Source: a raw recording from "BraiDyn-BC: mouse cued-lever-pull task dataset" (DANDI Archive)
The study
25 water-restricted, head-fixed mice learned over 15 sessions to pull a lever with the right forelimb within 1 s of a tone and hold it for water. The collection was made to relate cortex-wide activity to movement and to behavioural change during learning; rest and sensory-stimulation recordings were also made.

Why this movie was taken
It is one excerpt of training day 2 (112 of 220 trials rewarded), not chosen for its content. Male VGluT1-Cre::Ai162 mouse, 93 days old, awake; GCaMP6s in excitatory neurons reports population calcium, imaged through the intact skull. Olfactory bulbs top, visual cortex bottom, left hemisphere left. Left panel: blue-excited fluorescence. Right panel: blue minus violet dF/F against each pixel's 25th percentile in this clip, -8.5% (black) to +32.1% (white); some blood-flow signal remains on vessels. Nine raw frames averaged per frame, about 0.3 s apart, 0-59.4 s; no spatial scale. Tones (0.2 s) with successful pulls: 7.9, 17.9, 25.3, 33.7, 44.5 s (water 0.2-0.3 s later); with too-short pulls: 0.1, 3.8 s. Lever pulls and licks also occur without tones, e.g. 13.5-14.1, 29.6-29.9, 51.4-51.9, 55.6-55.8 s. Averaging blurs tone, pull and reward together.

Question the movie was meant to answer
Does activity across the dorsal cortex change around tones, pulls, licks and water, and if so where and when?

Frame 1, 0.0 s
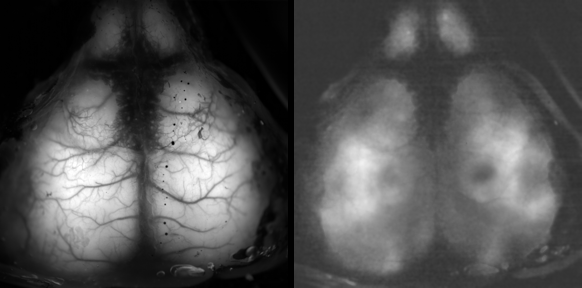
Across the dorsal cortex, excitatory neurons form a connected sheet: frontal and motor areas plan and drive movement, somatosensory areas map the body, retrosplenial cortex lines the midline, and visual areas lie at the back. Spikes admit calcium through voltage-gated channels, GCaMP6s binds it and brightens, so each pixel sums many cells and their processes. The sensor rises within tenths of a second but decays over roughly a second, so past activity lingers. The forelimb pull should chiefly engage the opposite, left sensorimotor cortex, whereas licking and arousal usually recruit both hemispheres. On day 2, with about half the trials rewarded, the experiment asks which areas join in around tone, pull, licks and water.

The cortex is already active and regionally uneven as the clip opens. Both hemispheres show high calcium in lateral, probably somatosensory, territory, strongest on the left, while the midline and much of the posterior cortex are lower. A matching medial patch on each side stays low within this active zone, more deeply on the right, perhaps a body-part representation left out. The olfactory bulbs are also raised. The tone at 0.1 s falls in or near this average, but activity this broad probably began earlier, with ongoing movement or arousal.

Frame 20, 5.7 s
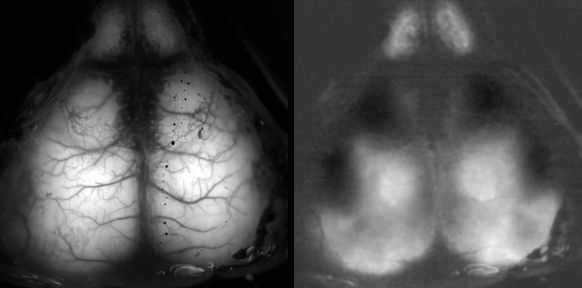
The cortex goes through two bilateral waves of activity, each around a tone with a too-short pull. By 0.9 s calcium concentrates in matching anterolateral sensorimotor foci, probably near the forelimb representations, during a pull and a bout of licking (0.1-1.5 s). It then shifts medially. Frontal and lateral areas drop just below baseline by 3.6 s, while medial and posterior cortex falls only part way, to about 10-16%. After the 3.8 s tone, a faster rise fills the medial patches, probably hindlimb or trunk cortex, and lifts posterior, probably visual, areas to nearly 30%. These patches, low at the start, are therefore not permanently left out. No lick contact accompanies this second wave, so licking is not needed for it.

The left medial patch is the brighter at 4.8 s, but the response in both hemispheres suggests body movement or arousal as well as the right-forelimb pull; the load sensor is above its session average. By 5.7 s, lateral frontal and lateral somatosensory areas have fallen below baseline again while medial and posterior cortex stay active. Because body movement is still raised over these seconds, stillness is a poor explanation. Region-specific effects of arousal fit better: in other mice, arousal first depolarizes visual cortex but hyperpolarizes barrel cortex [PMC5883328]. With neither pull rewarded, water is unlikely to be the cause.

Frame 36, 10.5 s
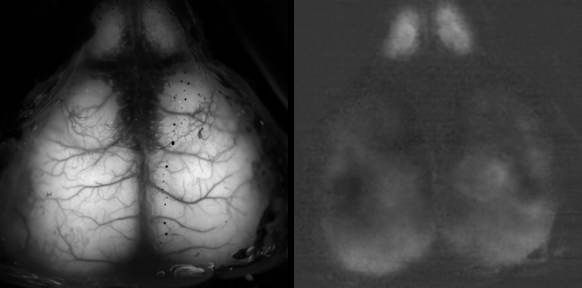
The cortex passes through a smaller bilateral wave around the first rewarded pull. The frontal and lateral low deepens to about -8% by 6.3 s, while medial and posterior activity from the previous trial halves. Medial frontal, probably secondary motor, cortex and lateral somatosensory foci then climb from 6.6-6.9 s, about a second before the 7.9 s tone. The load sensor is almost silent from 6 to 8 s, so body movement is an unlikely source; whisking, alertness or expectation while waiting remain possible. At 8.1 s the lateral foci, perhaps whisker cortex, stand out, slightly more on the left, and the suppressed lateral frontal areas have recovered.

By 9.0 s, after pull, licks and water, the medial patches are the strongest areas, and a narrower focus marks the anterolateral edge, perhaps mouth cortex engaged by licking. The right medial patch is larger, which a right-forelimb command alone would not predict; postural adjustment is one possibility. Posterior, probably visual, cortex peaks last, at 9.6 s. Frontal cortex fades first, then nearly everything by 10.5 s, leaving weak right medial and posterior signal. As the response is weaker than after the unrewarded 3.8 s pull, reward alone does not set its size.

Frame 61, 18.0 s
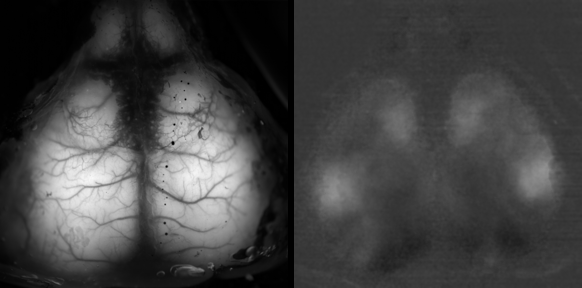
The cortex alternates between two bilateral patterns, and only the last comes near a tone. At 11.7 s almost all frontal cortex and lateral somatosensory cortex jump together to about 12-16% while medial and posterior areas stay low, then lose much of this within 0.6 s. No tone, pull or lick contact falls here and body load is low, so whisking or a self-generated population burst is a likelier source than the task. By 12.9 s only small lateral foci and a left posterior one remain.

With the untimed pull and licks at 13.5-14.1 s, the medial patches brighten on both sides with a strip running anterolaterally, a layout that fits hindlimb and forelimb somatosensory cortex, and the anterolateral edge rises too. Limb, postural and oral feedback therefore seems sufficient, without a tone. Nearly the whole cortex then falls slightly below baseline between 15.3 and 16.2 s. Frontal cortex recovers first, while medial and posterior areas are still low at 16.8 s.

Medial frontal and lateral somatosensory activity builds from about 17 s, before the 17.9 s tone and with the body nearly still, and is clear at 18.0 s, much as at 8.1 s. Waiting, alertness or whisking are likelier causes than tone or water. The olfactory bulbs peak at 14.7 s, after the pull and licks, and are near baseline as the frontal pattern returns; they follow the movement phase, perhaps with sniffing or licking.

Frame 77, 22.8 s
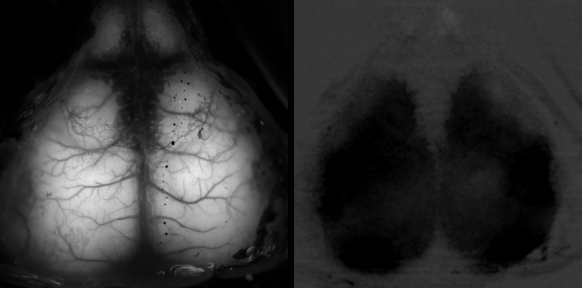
The cortex repeats the sequence of the first rewarded trial, then enters its deepest quiet so far. By 18.9 s the medial frontal signal has dropped, and activity has moved to the medial hindlimb/trunk patches, their forelimb-directed strip on the right, and the anterolateral edge foci, probably mouth cortex driven by licking. This handover fits waiting or preparation giving way to limb, postural and oral feedback, in the seconds of strongest body movement since the clip opened. The olfactory bulbs rise too, perhaps with sniffing or licking. Posterior, probably visual, cortex strengthens by 19.5 s; frontal cortex then fades first, while medial patches linger to 20.4 s.

After a near-global low at 21.0 s, both frontal areas jump to about 11% at 21.6 s, as the mouse makes a single momentary lever pull at 21.7 s with no tone or lick contact. The pull, or a wider body or whisker twitch that includes it, is a likely correlate, although the rise begins a frame earlier. The burst lasts under a second, and both hemispheres then fall far below baseline by 22.8 s, as body load stays low. Blue fluorescence itself drops about 7% and the blood-sensitive reference does not, so blood absorption did not create this low. Falling arousal or a synchronized pause in firing could explain it. Since the baseline is the clip's 25th percentile, 'below' means unusually low, not silent or necessarily inhibited.

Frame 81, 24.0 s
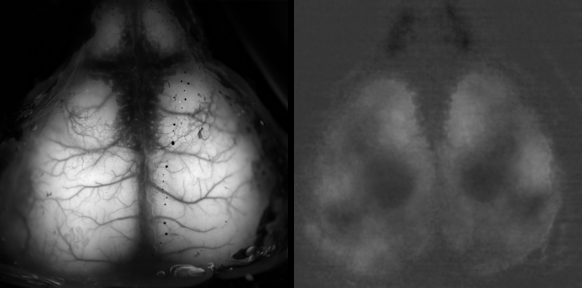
The cortex rebounds from its deep low into the medial frontal and lateral somatosensory pattern seen around 7.2, 11.7 and 18.0 s. Recovery runs front to back: lateral frontal cortex leads on the right at 23.1 s, both frontal areas rise by 23.4 s while posterior cortex is still low, and posterior areas follow by 24.0 s. Lateral somatosensory cortex, probably whisker cortex, goes from the deepest low at 23.1 s to a bright focus at 23.7 s, stronger on the right. Such a fast reversal suggests that neurons resume firing together, and makes slow blood-volume change a less likely main cause.

The rebound comes over a second before the 25.3 s tone, so a tone or water did not trigger it. Renewed whisking or arousal is probable, or a spontaneous rebound after a synchronized pause. Medial hindlimb/trunk patches stay low, arguing against strong limb feedback. The olfactory bulbs fall as cortex rises, again varying separately.

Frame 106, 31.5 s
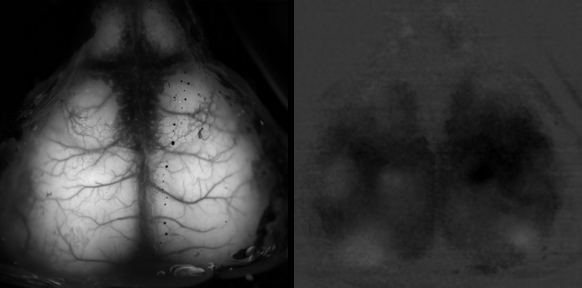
The cortex runs the rewarded-trial sequence a third time, then repeats its later half without a tone. At 25.2 s, about tone onset, medial frontal and lateral somatosensory cortex are still active and the hindlimb/trunk patches low; left posterior, probably visual, cortex is already up. By 26.4 s, after pull and water, those patches and the anterolateral edge foci, probably mouth cortex, have taken over on both sides. Posterior cortex reaches a second, bilateral peak at 27.0-27.3 s as medial frontal activity drops. This lateness suits movement, arousal or eye movement better than a response to the tone.

By 28.5 s frontal and sensorimotor cortex is below baseline. At 28.8 s, with a single momentary pull and no tone or lick contact, the whole frontal cortex and its lateral border leap from about -5% to 11-16% on both sides, while central sensorimotor cortex stays deeply low. Most of this is gone at 29.1 s. A twitch that includes the lever arm, or a self-generated burst, could produce it; it resembles the one at 21.6 s.

Around the untimed pull and licks at 29.6-29.9 s the pattern reverses: lateral and edge foci rise first, and by 30.3 s the medial patches and the right forelimb-directed strip are bright, supporting limb feedback without a tone. By 31.5 s nearly all cortex is low, most deeply on the right, a post-movement quiet like that at 22.8 s.

The olfactory bulbs, low at 29.1 s, rise again with this movement phase; shared sniffing or licking is possible.

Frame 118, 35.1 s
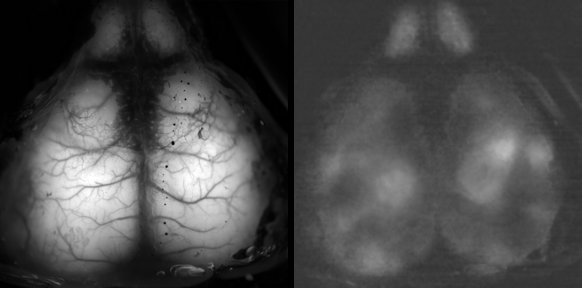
The cortex falls into another deep quiet, rebounds before the tone, and then runs the rewarded-trial sequence a fourth time. Both hemispheres bottom out at 32.1 s, most deeply in right frontal and lateral sensorimotor cortex. By 32.7 s medial frontal and lateral somatosensory foci are active, a second before the 33.7 s tone, repeating the rebound near 23-24 s; renewed whisking or arousal remains likely.

Around tone and pull, by 33.9 s, this activity broadens across frontal and lateral cortex while posterior cortex stays low. That extra recruitment fits the tone, motor command or both. The anterolateral edge foci, probably mouth cortex, sharpen by 34.5 s as the medial patches and left visual cortex rise. By 35.1 s frontal activity has faded, and the strongest signal is a right strip running from hindlimb/trunk to probable forelimb cortex. This lies on the pulling limb's own side, so left-limb movement or bracing may contribute. The olfactory bulbs, low during the rebound, now rise strongly, perhaps with sniffing while drinking.

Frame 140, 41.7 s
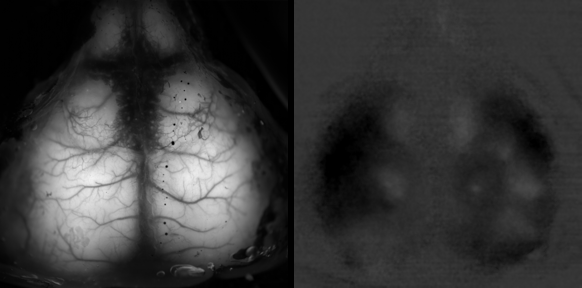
The cortex finishes the rewarded-trial sequence, then follows a series of untimed pulls with further waves. At 36.3 s both medial hindlimb/trunk patches and posterior, probably visual, cortex are active while medial frontal cortex is already low. Most areas drop by 37.5 s, frontal cortex deepest. The mouse then pulls and licks at 37.5-38.0 s, and by 38.4 s the medial patches, their forelimb-directed strips and posterior cortex are bright again on both sides, with brief edge foci at 38.1 s. Limb, postural and oral feedback with arousal fits this, and neither tone nor water is needed. A second pull at 39.3-39.5 s is followed by a new rise at 39.6 s in the right patch and strip, on the pulling limb's own side, as posterior cortex fades.

By 40.2 s frontal and lateral cortex are well below baseline. Within 0.6 s, around a momentary pull at 40.6 s without lick contact, both frontal areas surge to about 16-19% at 40.8 s, the largest frontal signal of the clip so far, and lateral somatosensory cortex joins. More than half of it is lost by 41.1 s. A brief twitch including the lever arm is a likely correlate. Similar bilateral frontal bursts also occur as epileptiform events in some GCaMP6 mouse lines [PMC5604087], which fluorescence alone cannot exclude.

At 41.7 s lateral frontal and lateral sensorimotor cortex again lie far below baseline, most extensively on the left, while medial cortex stays near it, so this is not a global pause. Local inhibition or reduced facial input could contribute; neither was measured. The olfactory bulbs decline from their post-reward high to near baseline, after a brief rise following the pull and licks.

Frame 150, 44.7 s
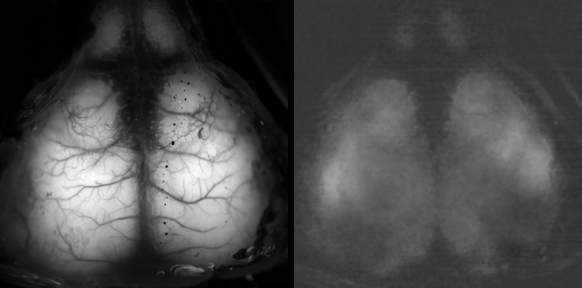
The cortex again rebounds from its lateral low into the medial frontal and lateral somatosensory pattern, then broadens its activity around the fifth rewarded tone. By 42.3 s both medial frontal areas, probably secondary motor cortex, and the right lateral focus, probably whisker cortex, are active; the left focus catches up by 43.8 s. Posterior cortex stays low, especially on the right, so this is selective recruitment rather than uniform arousal. It begins about two seconds before the 44.5 s tone, as in earlier rebounds, so whisking, alertness or expectation is likelier than the cue. The similar tone-free episode at 11.7 s argues against a strictly task-locked signal.

After slight waning at 44.1 s, calcium rises by 44.7 s across medial, midline and left posterior cortex, while lateral foci persist. Tone, pull and arousal could all contribute; a response to water has had little time to develop. The olfactory bulbs, low at 43.2 s, now rise too, perhaps with sniffing. No left-dominant forelimb focus emerges.

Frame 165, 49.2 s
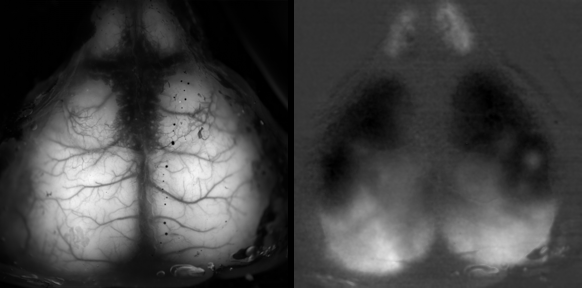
The cortex completes the rewarded-trial sequence a fifth time, then splits into active posterior and quiet anterior halves. By 45.6 s, after pull and water, the medial hindlimb/trunk patches light up on both sides, more on the right. By 46.2 s they join strips toward probable forelimb cortex while medial frontal activity wanes, again fitting limb and postural feedback. Most of this has faded by 47.1 s.

A second wave without a tone builds from 47.7 s and peaks in posterior, probably visual, cortex at 48.6 s, at about 28% on the left and 21% on the right. The olfactory bulbs rise with it, to 14-17%, and body load is raised. A momentary pull at 48.4 s comes after the wave has begun, so it is part of this active episode rather than its trigger. Three to four seconds after the cue, the wave is unlikely to be a direct response to tone or water; body movement with arousal, eye movement or visual input is likelier.

By 49.2 s frontal and lateral sensorimotor cortex plunge while posterior cortex stays high, so a global pause does not explain the pattern. Reduced body movement fits poorly: in this mouse at rest before training, vigorous body movement came with the same high posterior and low frontal cortex. Arousal that drives visual cortex while hyperpolarizing barrel cortex, as in other mice [PMC5883328], or local inhibition, is a better candidate. A small focus persists within the right lateral low, perhaps a few whisker or face representations still being driven.

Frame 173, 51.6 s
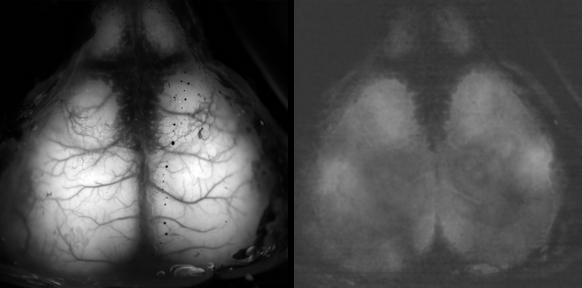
The cortex lets its posterior wave die away, is crossed by a brief frontal burst, falls into another sensorimotor low, then rebounds along the midline before activity spreads sideways. Posterior, probably visual, cortex stays high at 49.5 s and fades over more than a second, as sensor decay after reduced firing would allow. At 49.8 s both frontal areas leap from near baseline to about 12-17%, lateral frontal cortex most, and lose half of that by 50.1 s. No tone, pull or lick contact is recorded here, so this burst, like that at 11.7 s, is not tied to the lever; an unmonitored whisker or face movement, or a self-generated event, remains possible. By 50.7 s frontal and sensorimotor areas are low again, deepest on the right.

By 51.3 s medial frontal, probably secondary motor, cortex and midline retrosplenial cortex form one active band, while the hindlimb/trunk areas stay low. Arousal or movement preparation could recruit retrosplenial cortex with its frontal partners just before the next movement. At 51.6 s, during the untimed pull and licks, activity is broad, with bright lateral foci, probably whisker or mouth cortex. No tone or water is needed.

The olfactory bulbs, still high at 48.6 s, drop to near or below baseline by 49.5 s while posterior cortex remains active. The blood-sensitive reference changes little in the bulbs, so this is mainly a loss of their own signal, perhaps as sniffing stops.

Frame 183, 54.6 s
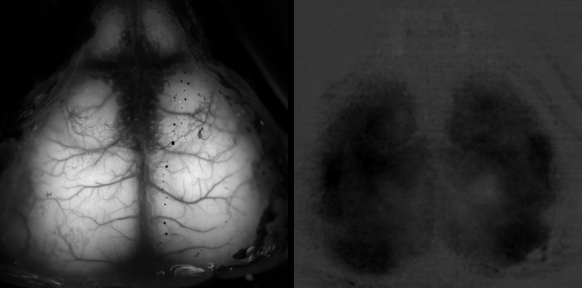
The cortex runs the later half of the rewarded-trial sequence after untimed pulling and licking, then drops into two successive lows with a brief frontal burst between them. By 52.2 s the medial hindlimb/trunk patches, a right strip toward probable forelimb cortex and the anterolateral edge foci, probably mouth cortex, are active along with posterior, probably visual, cortex. With no tone or task water, this strengthens the case for limb, postural and oral feedback plus arousal. Medial frontal cortex is already fading at 52.5 s.

By 53.1 s frontal and lateral sensorimotor cortex fall far below baseline while the patches, strip and visual areas stay bright, so the first low is selective, as at 49.2 s. At 53.7 s frontal cortex jumps to about 7-11% on both sides as the patches fade, again without a recorded tone, pull or lick, and this is gone by 54.3 s.

By 54.6 s both hemispheres are low, now including visual cortex, with only a faint right medial remnant. Blue fluorescence itself dims by about 3-6%. The violet reference is, if anything, slightly raised, so extra blood absorption cannot be the cause, though subtracting that reference makes the lateral low look about twice as deep. A pause in firing or falling arousal is likely; the body is fairly still.

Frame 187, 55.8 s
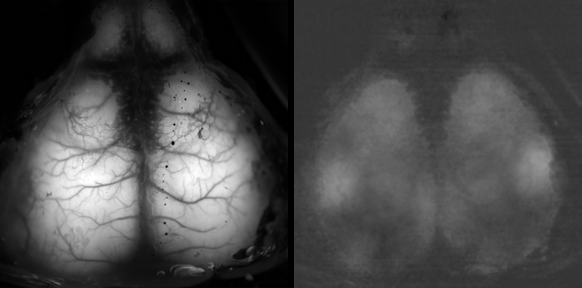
The cortex rebounds from its deep low in stages, and the first stages precede the untimed pulling or licking at 55.6-55.8 s. Frontal and midline areas return to near baseline by 54.9 s, while lateral sensorimotor cortex stays deeply low, most widely on the left. By 55.2 s the lateral somatosensory foci, probably whisker cortex, have gone from this low to bright on both sides within about 0.3 s, suggesting a synchronous burst of input, perhaps from renewed whisking. The cortex beside and behind them stays low, from incomplete recovery or local inhibition.

Frontal cortex strengthens by 55.5 s, with a small left posterior, probably visual, focus, while probable limb cortex is still low. As the movement occurs, activity spreads by 55.8 s into limb and midline retrosplenial cortex, as at 51.6 s. The similar broadening at 33.9 and 44.7 s therefore need not reflect the tone; motor command, early limb feedback or arousal could suffice.

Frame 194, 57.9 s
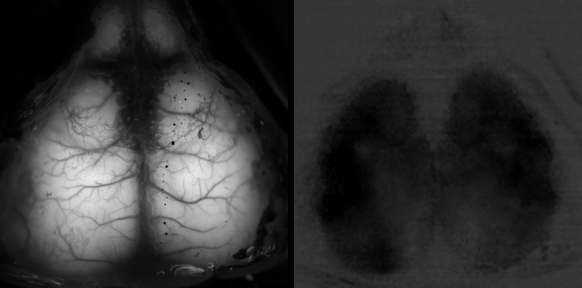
The cortex passes from movement-phase activation into a posterior-dominated state, fires one brief paired burst, then drops into another deep low. By 56.1 s, just after the untimed pull and licks, both limb patches and their strips are active, with a small right focus in probable forelimb cortex, again fitting limb feedback without a tone. Frontal cortex fades first, by 56.4 s. At 57.0 s medial posterior cortex, probably retrosplenial and medial visual, stays weakly active while frontal and lateral areas are low.

At 57.3 s four foci appear together: one in each medial frontal area and one in each lateral somatosensory area, strongest on the right. They lie near whisker motor and whisker sensory cortex as mapped in other head-fixed mice, where driving either area moves the whiskers [PMC5798595]. A whisk or whisker contact could therefore drive this pairing; it strengthens the whisking reading of earlier rebounds, although no whisker signal was recorded.

By 57.6 s the foci have mostly gone as the surrounding cortex sinks below baseline. The same drop is present in blue fluorescence while the blood-sensitive reference is almost flat, so it reflects the calcium signal rather than blood flow. By 57.9 s the low includes posterior cortex, again suggesting a widespread pause.

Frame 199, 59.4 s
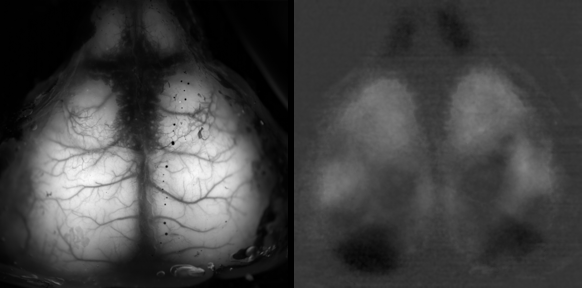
The cortex climbs out of its low in two steps: a brief paired burst, then a broader frontal wave. Both hemispheres stay deeply low through 58.2 s. By 58.5 s the medial frontal and lateral somatosensory foci, probably whisker motor and sensory cortex, reappear together. The left lateral focus is now strongest, whereas the right led at 57.3 s, so a changing whisker input on either side is likelier than right-forelimb control. The burst wanes by 58.8 s. Frontal cortex then fills in on both sides by 59.1 s, and the lateral foci strengthen again by 59.4 s, with a faint retrosplenial rise.

Limb patches and lateral visual cortex stay low and the olfactory bulbs sink, so this is selective recruitment, probably whisking, alertness or preparation. No listed tone or pull falls here.

Across the clip, activity does change around trials, as a bilateral frontal/lateral phase followed by limb, oral and posterior phases. Because similar sequences occur without tones or water, movement and internal state probably explain much of it; averaging cannot isolate the cue or reward.

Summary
Excitatory neurons across the dorsal cortex work as linked sensory and motor areas, and GCaMP6s reports their pooled calcium. In this mouse the cortex moved repeatedly through a few bilateral patterns. Medial frontal, probably secondary motor, and lateral somatosensory, probably whisker, cortex rose while the body was nearly still, mostly before tones (7.2, 17.7, 24.0, 32.7, 43.5 s) but also without one (59.4 s). At pulls, activity then moved to probable mouth cortex, strips toward forelimb cortex, medial hindlimb/trunk patches and, less regularly, posterior cortex (9.0, 18.9, 26.4, 34.5-35.1, 45.6, 52.2 s), while frontal cortex faded early. Medial and posterior areas followed body load; the balance of frontal/whisker over medial/posterior activity ran opposite to it.

Short frontal bursts of about 10-19%, under a second wide, broke in at 11.7, 21.6, 28.8, 40.8, 49.8 and 53.7 s; three fell at momentary pulls. Between waves the cortex fell into widespread lows (22.8, 32.1, 54.6, 57.9 s) or selective frontal/lateral lows (6.3, 41.7, 49.2, 53.1 s). The olfactory bulbs usually rose after pull-and-lick bouts.

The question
Partly. In the first second after the five rewarded pulls, mouth-edge, limb-strip and medial areas rose by about 8-11% on average, more than at random times. Posterior areas rose 4-7%, less reliably. Five untimed pull-and-lick bouts without tone or water gave matching rises of about 10-13%, so neither cue nor water is needed. Frontal and whisker areas did not rise further at rewarded pulls, because they were already up half a second before; before untimed bouts they were not. The changes were bilateral, and the forelimb strip rose more on the right, the pulling limb's own side, in eight of ten pulls, so no contralateral forelimb command stands out.

The movie does not show what causes the changes. Tone, pull, licks and water fall too close together to separate here, the pre-tone rise could reflect waiting, whisking or stillness, and five rewarded trials cannot show learning. The opposition between the two patterns also appears in this mouse at rest before training, so it does not depend on the task.

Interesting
1. Frontal and lateral somatosensory foci often rise together, sometimes as brief pairs (57.3, 58.5 s), with the stronger side changing, near sites where stimulation moves the whiskers [PMC5798595]. This could be whisker motor and sensory cortex engaged during whisking. The pattern is clear; the cause is moderately likely. Whisker video, then whisker trimming or facial-nerve block, would test it.

2. Frontal and lateral cortex can fall far below baseline while posterior cortex stays active (49.2, 53.1 s), with body load average or above. Arousal that drives visual but suppresses barrel cortex [PMC5883328], or local inhibition, could separate them. I am confident of the split and unsure of its cause. Pupil and face video with imaging of inhibitory neurons would distinguish these.

3. Bilateral frontal bursts appear and vanish within about a second (40.8, 49.8 s), and this mouse has them at rest too. Twitches, normal population bursts, or epileptiform events seen in some GCaMP6 lines [PMC5604087] could cause them. They are real fluorescence changes; their nature is open. Field-potential recording with face and paw video would tell.

4. Widespread lows end in rapid, patterned rebounds (22.8-24.0, 54.6-55.8 s). Pauses in firing or dips in arousal could cause them. Blue fluorescence itself dims while the violet reference does not, so they are probably neural; electrode recordings with pupil tracking would test this.

